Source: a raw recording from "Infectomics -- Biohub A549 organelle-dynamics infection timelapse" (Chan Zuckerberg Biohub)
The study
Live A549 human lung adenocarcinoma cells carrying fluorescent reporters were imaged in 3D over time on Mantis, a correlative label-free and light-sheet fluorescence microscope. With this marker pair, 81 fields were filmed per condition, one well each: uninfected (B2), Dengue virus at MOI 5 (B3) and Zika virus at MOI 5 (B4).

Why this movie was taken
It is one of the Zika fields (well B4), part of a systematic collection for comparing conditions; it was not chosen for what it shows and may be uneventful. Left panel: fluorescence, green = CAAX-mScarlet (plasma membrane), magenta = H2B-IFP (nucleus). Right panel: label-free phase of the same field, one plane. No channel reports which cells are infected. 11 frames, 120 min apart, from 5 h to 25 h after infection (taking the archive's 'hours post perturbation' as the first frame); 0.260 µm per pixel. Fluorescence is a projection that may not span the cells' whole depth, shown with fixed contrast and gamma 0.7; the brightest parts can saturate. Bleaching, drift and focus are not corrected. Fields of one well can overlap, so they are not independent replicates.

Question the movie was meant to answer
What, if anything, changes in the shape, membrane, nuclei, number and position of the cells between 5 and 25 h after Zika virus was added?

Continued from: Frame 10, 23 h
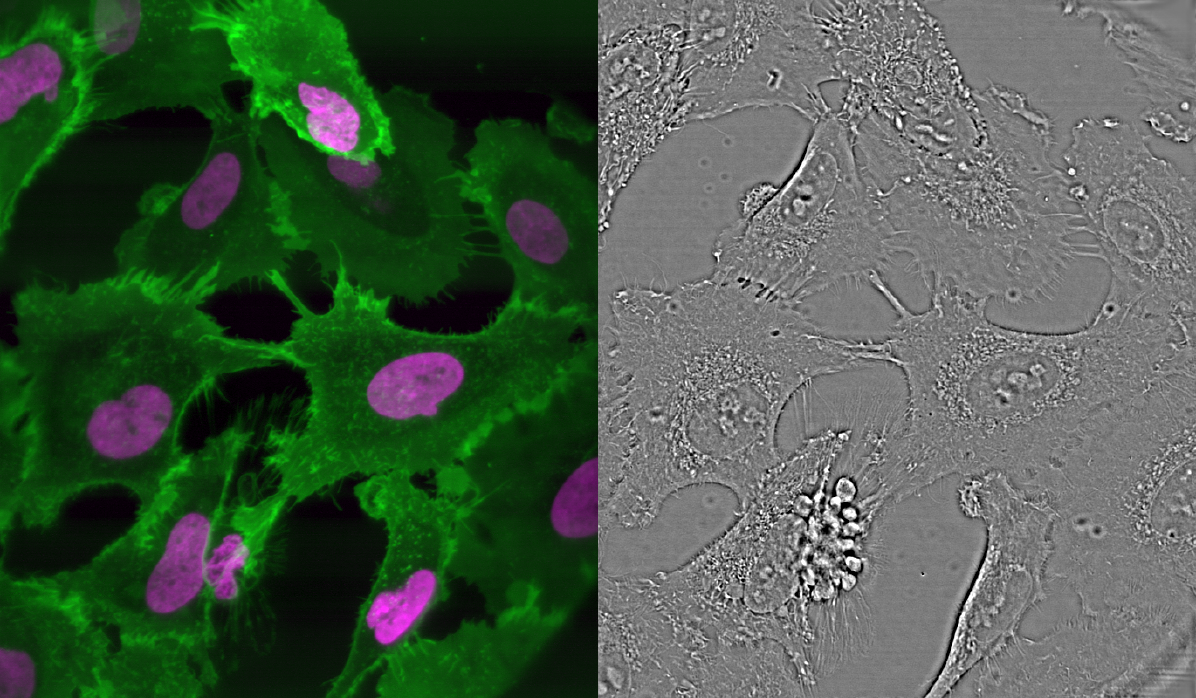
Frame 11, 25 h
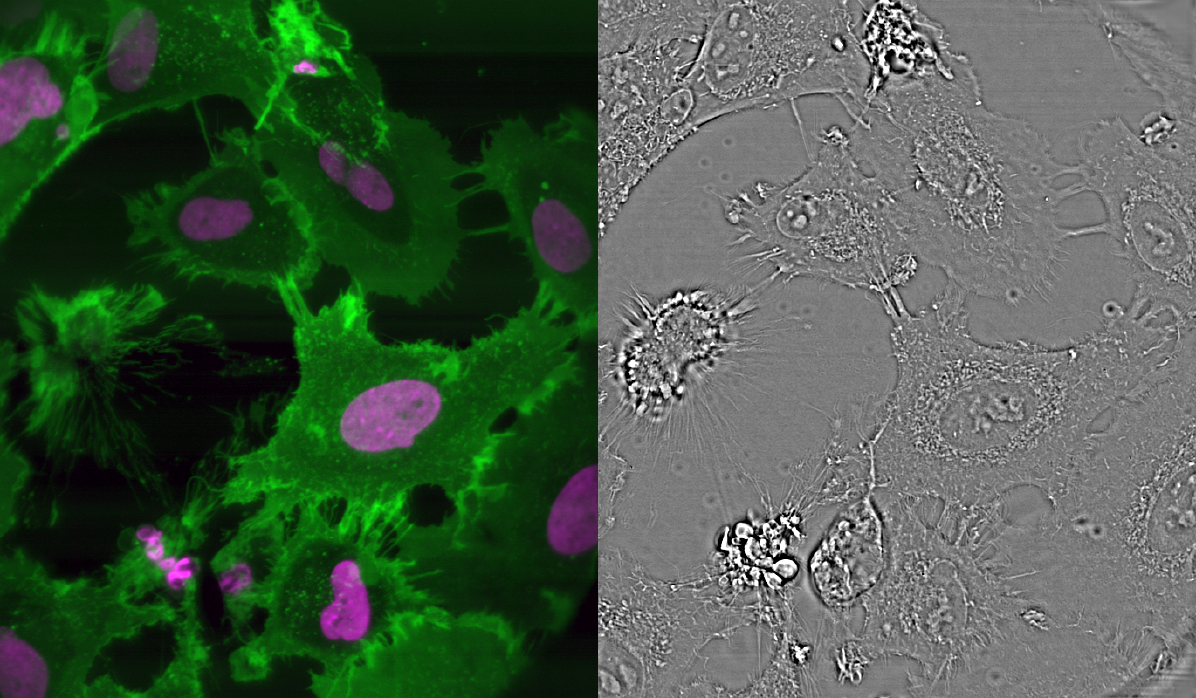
Cell loss has become clustered, while another cell is probably dividing. In the lower pair, the partner's smooth nucleus is gone. Bright, condensed H2B fragments lie among refractile blebs, with a second crumpled H2B remnant near a shrunken, granular body, so both cells are probably apoptotic, though I cannot assign each remnant. The bright upper neighbour has collapsed into a granular mass with a small, dense H2B remnant, leaving membrane strands behind. Its compact nucleus at 23 h may therefore have been early condensation rather than mechanical load.

The left central cell has rounded into a two-lobed, beaded body about 30 µm long, notched at its waist and ringed by long retraction fibres. A faint H2B signal lies in each lobe, about 12 µm apart, as expected if separated chromosomes sit above the fluorescence depth. Late mitosis or cytokinesis is therefore likelier than death, since dividing cells also bead and bleb; fragments in a dying cell are not excluded without the next frame.

The right central cell and dim-H2B pair survive, and the cell from below has spread. Zika cytopathic effect could explain the deaths, as could imaging stress or local death signals; this field alone cannot distinguish them.

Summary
A549 cells crawl by actin-driven protrusion, adhesion and contraction, so this sparse group kept changing shape and contacts. At 5 h its cells were spread, and all but the uppermost were plainly in interphase. By 7 h that dim-H2B cell had been replaced by two similar cells, probably its daughters, which later shared a membrane-rich seam. The right central cell contracted and ruffled at 7–9 h, then recovered from 11 h. Its folded nucleus rounded as it re-spread, indicating reversible deformation rather than early death. From 13 to 21 h, neighbours traded contacts, closed and reopened gaps, and advanced broad lamellae.

Between 21 and 25 h the group lost cells. The tall lower cell collapsed into blebs by 23 h. By 25 h its partner and the bright upper neighbour also appeared to have died, leaving condensed or crumpled H2B. The left central cell had rounded into two lobes with a faint H2B signal in each, so it was probably dividing. The right central cell and the dim-H2B pair stayed spread.

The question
The movie answers partly: it shows what changed, but not whether Zika caused it. Shape, ruffling, contacts and position changed throughout, mostly reversibly (7–21 h). Nuclei folded, bent and recovered, except in the cells that later collapsed. Number rose through one probable division (5–7 h) and cells moving into view, then three probable deaths followed (21–25 h), with a second probable division under way at 25 h. No distinctive viral change was evident in the tracked cells before this late cluster. Three uninfected fields, viewed over the same hours, showed division, ruffling and lobed nuclei but no comparable collapse with condensed H2B. Two other Zika fields did contain such dying cells, and some cells there had large vacuoles around the nucleus, like the ER-derived vacuoles described in Zika infection (PMC6971992). This makes a Zika cytopathic effect more plausible. It remains unproven: infection is unmarked, few fields were compared, each condition is one well, and in other work at low dose over days A549 cells died mainly when they lacked the sensor RIG-I (PMC7349056). Counting deaths across all B2 and B4 fields, with an infection marker, would be needed.

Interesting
1. The adjoining lower cells, possibly sisters, died within about four hours of each other. They could share infection or an inherited death-prone state, or one could have affected the other. The timing is fairly certain; their kinship and the cause are not. Lineage tracking with caspase and viral-antigen reporters, compared with unrelated neighbours, would test this.

2. The right central cell carried a conspicuous granular ring around its nucleus from about 19 to 25 h, and the left central cell a partial one until it rounded. Uninfected cells show similar rings, so this is probably the ordinary crowding of mitochondria, ER or vesicles seen when a cell spreads thin, and it is not evidence of infection. Staining for mitochondria, ER, lysosomes, lipid and Zika NS proteins would identify it.

3. The same cell's nucleus went from narrow and folded to a larger, smoother oval, its projected area rising from about 184 µm² at 5 h to 405 µm² at 25 h. Spreading probably flattened it, but its summed H2B signal also roughly doubled between 7 and 25 h while several neighbours' fell, so growth through the cell cycle may contribute. Part of that rise could come from more of the nucleus lying within the imaged depth. Measuring 3D nuclear volume and integrated H2B, with myosin inhibition and a cell-cycle reporter, would separate these.

